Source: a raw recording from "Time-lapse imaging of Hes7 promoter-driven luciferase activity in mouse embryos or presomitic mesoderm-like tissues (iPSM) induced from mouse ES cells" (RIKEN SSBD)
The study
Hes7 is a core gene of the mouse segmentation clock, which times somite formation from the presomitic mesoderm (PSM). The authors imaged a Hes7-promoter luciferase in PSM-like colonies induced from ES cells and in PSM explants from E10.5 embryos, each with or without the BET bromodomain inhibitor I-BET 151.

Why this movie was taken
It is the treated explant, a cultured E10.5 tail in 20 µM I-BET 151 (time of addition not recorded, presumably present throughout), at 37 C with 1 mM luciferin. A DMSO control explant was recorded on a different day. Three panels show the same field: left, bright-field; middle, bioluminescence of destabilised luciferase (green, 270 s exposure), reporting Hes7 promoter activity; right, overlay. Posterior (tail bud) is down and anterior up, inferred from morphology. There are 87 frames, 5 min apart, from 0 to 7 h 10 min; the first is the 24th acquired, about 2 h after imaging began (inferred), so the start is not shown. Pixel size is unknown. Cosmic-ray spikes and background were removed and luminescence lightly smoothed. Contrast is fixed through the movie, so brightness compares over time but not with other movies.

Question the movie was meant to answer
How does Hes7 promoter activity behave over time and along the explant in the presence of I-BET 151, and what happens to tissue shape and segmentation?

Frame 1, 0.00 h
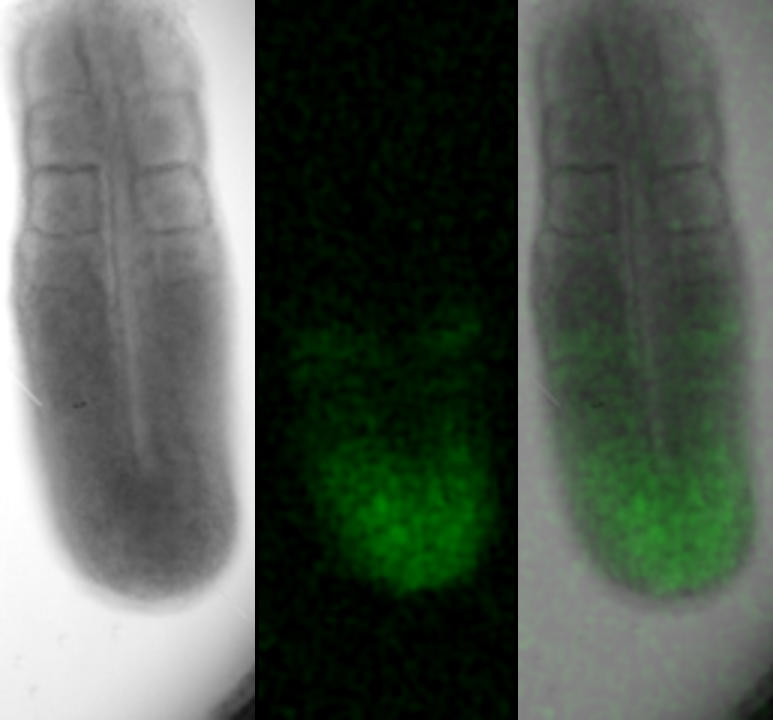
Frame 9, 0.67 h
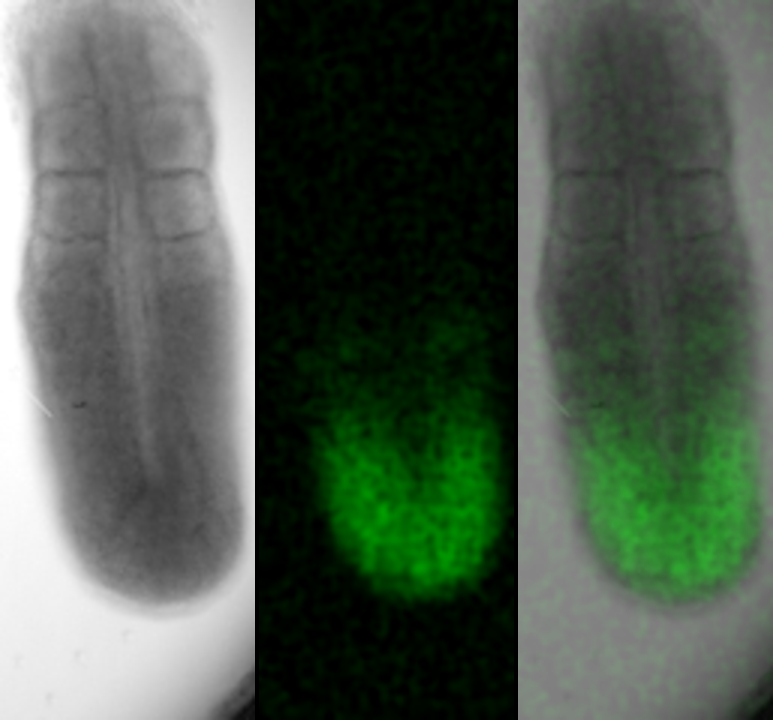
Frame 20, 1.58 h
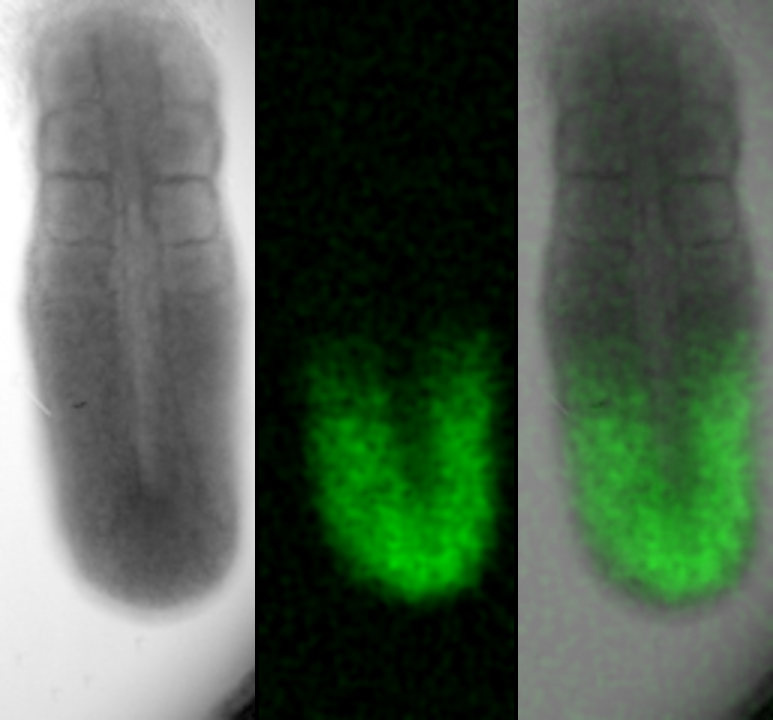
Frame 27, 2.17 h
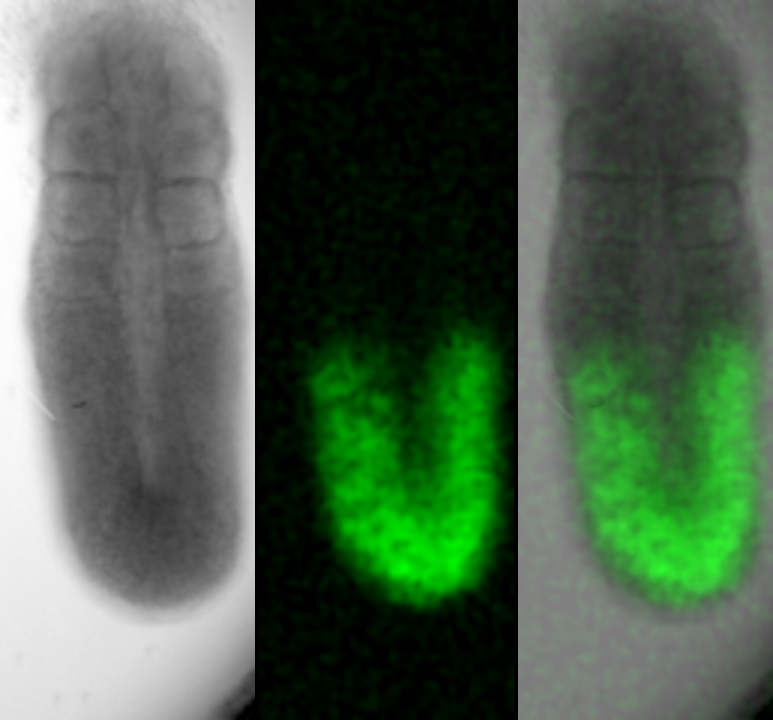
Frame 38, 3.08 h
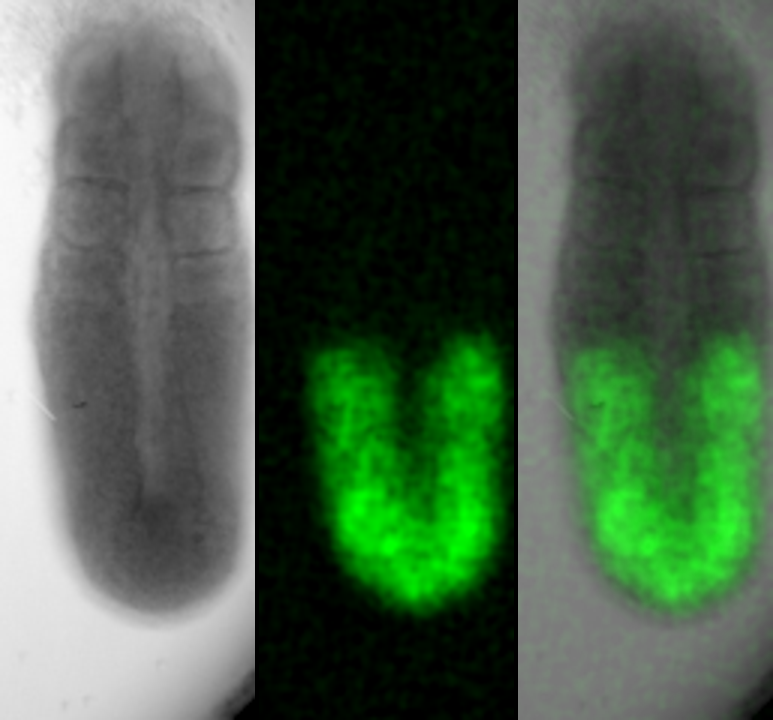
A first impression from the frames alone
The explant makes one long Hes7 pulse and never restarts; this could be two drug effects in sequence, derepression and then loss of activation. Frames: luciferase rises for about 3 h throughout the tail bud and PSM, holds a broad plateau near 3 h, then falls for about 4 h to roughly a tenth of peak with no second rise. According to the notes, the DMSO explant cycles every 2.5-3.2 h. Established: Hes7 protein represses its own promoter, and BET inhibition lowers transcription of many genes. Inference: simple loss of promoter drive predicts a small, early decline, yet the promoter first climbs well above its starting level and stays on too long. The drug may first weaken the repressor arm (less Hes7 protein), which would lengthen the on-phase, and later exhaust an activator such as Tbx6, Notch or Wnt/Fgf input. A clock slower than 7 h, or failing metabolism, remains possible.

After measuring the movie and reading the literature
One long Hes7 pulse in a drug-treated tail
In the one drug-treated mouse embryo tail filmed, the segmentation-clock gene Hes7 came on as a single wave, stayed on longer than in the one untreated tail along the two side arms (though not at the tail tip), then faded to about a tenth of its peak without starting again within seven hours.

The mechanism proposed for this movie cannot be tested here: there is one treated explant, one control, no Hes7 protein, and no constitutive luciferase. What follows separates what is seen from what is inferred.

Hes7 protein represses its own gene, and in the presomitic mesoderm (PSM) this drives waves every two to three hours (established knowledge). In the treated tail luminescence climbs from 0.28 of peak, tops out at 3 h and falls to 0.09 by 7 h. A second peak shows in 2 of 40 treated boxes and 23 of 40 DMSO boxes. No clock-period rhythm is hidden in the curve, although an added 10% rhythm was detected.

The wave switches on normally, posterior first, and in mid-PSM it rises no more than DMSO does. So the climb is not evidence of failed repression. The ending is what differs. Along both PSM arms the on-time is about 1.6 to 2.5 times DMSO, and the arms fade from the anterior end, opposite to DMSO. Against this, the tail bud is not on for longer than in DMSO, so the claim covers the arms only.

Could handling of the data produce it? Widths are alike in boxes of 12 to 48 px, so box averaging is not the cause, but single cells are not resolved. The excerpt begins about 2 h into imaging, so earlier pulses and the early drug response are unseen, and 7.2 h cannot exclude a very slow clock. The authors' temporal background reduction could not be tested; the same method was applied to DMSO.

In a toy feedback model, fading drive alone reproduced the pulse in at most 2% of 1,621 parameter sets and weaker repression alone in none; both together did so in 1-24%, and with a lag in 7-36%. This favours two effects without proving them, since most sets fail and the model's control pulses are too narrow. A sequence is not required. General decline, cells out of step and loss of luciferase chemistry remain; the DMSO tail itself dims to 0.38.

The nearest paper is the source, PMC5869006. It already reports, with n=3, that I-BET 151 abolishes oscillation and segmentation, and Fig. 7L probably plots this trace. It calls expression 'steady'; this movie instead shows one overlong wave and near loss. Bright-field agrees on segmentation, with at most one faint new border against about three in DMSO. The nearest logic is in Fgf4 mutants, where lower Hes7 weakens self-repression (PMC7717904). What is left as new is the shape of the response, in 1 of 1 treated movies.

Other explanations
1. Falling drive or general tissue decline, without weaker repression (23%). For: DMSO total also falls to 0.38; somite borders fade and the explant blurs; tail bud not lengthened. Against: met the criteria in at most 2% of toy sets.

2. Cells out of step, so single-cell pulses average to a hump (12%). For: source says treated iPSM still 'fluctuates' while the population is steady. Tested in part: treated widths are alike in 12-, 24- and 48-px boxes (anterior 2.1, 2.1, 2.1 h left; 2.3, 2.4, 2.1 right), so averaging over these boxes does not create them. A 12-px box is 4 source pixels of a thick tissue, so single cells remain untested. It also needs a second cause for the fall.

3. Clock slower than about 7 h (8%). For: smooth wide hump. Against: anterior-first fading. The record is too short to exclude it.

4. Luciferin, ATP or oxygen loss, or drug acting on luciferase (12%). For: no constitutive luciferase. Against: steepest fall is -1.18 per h anteriorly and -0.83 in tail bud, so not a single common factor; a near 0.6 h fall half-time argues against strong enzyme stabilisation. May contribute.

5. General transcription release by BET inhibition (5%). PMC6280123 reports more total RNA but fewer polyadenylated transcripts; the rise here is ordinary in size.

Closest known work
Nearest: PMC5869006 (source; passages opened). Same drug, reporter and tissue; loss of oscillation and segmentation already reported. Left as new: the shape (one lengthened pulse, anterior-first fading, near loss) and any cause for it.

PMC7717904 (passages opened): Fgf4 loss lowers Hes7; weaker self-repression is inferred, and 80% Hes7 reduction severely dampens oscillation. Same logic; genetic, no drug.

PMC12516320 (passages opened): Cdh2 knockout lowers FGF signalling and ends Hes7 oscillation early in iPSM; no long last pulse in what I read.

PMC4173035 (passages opened): less Hes7 protein, damped oscillation; no drug.

PMC6280123 (passages opened): BET inhibitors raise total RNA but lower most polyadenylated transcripts; cancer cells.

PMC8443787 (passages opened): I-BET151 lowers Notch1 and Hes1 in glioma; suggests one activator that could be lost.

PMC3541138 (abstract only): Tbx6 and Wnt control Hes7.

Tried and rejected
Longer on-time everywhere: rejected, the tail bud is no longer than DMSO. Size of the rise as evidence of derepression: rejected. My first small toy was too favourable; a wide scan replaced it and left the two-part cause possible, not required. Hidden rhythm: none found with 10% detectable. Box averaging as cause of the width: not supported down to 12 px. Repeated frames, saturation, flash, drift: do not explain the curve. Back-calculated promoter activity (assumed 15-25 min reporter half-life): still one hump, peak at 2.2-2.5 h. Guessed iPSM file: refused. Ten searches found no other BET study of the segmentation clock.

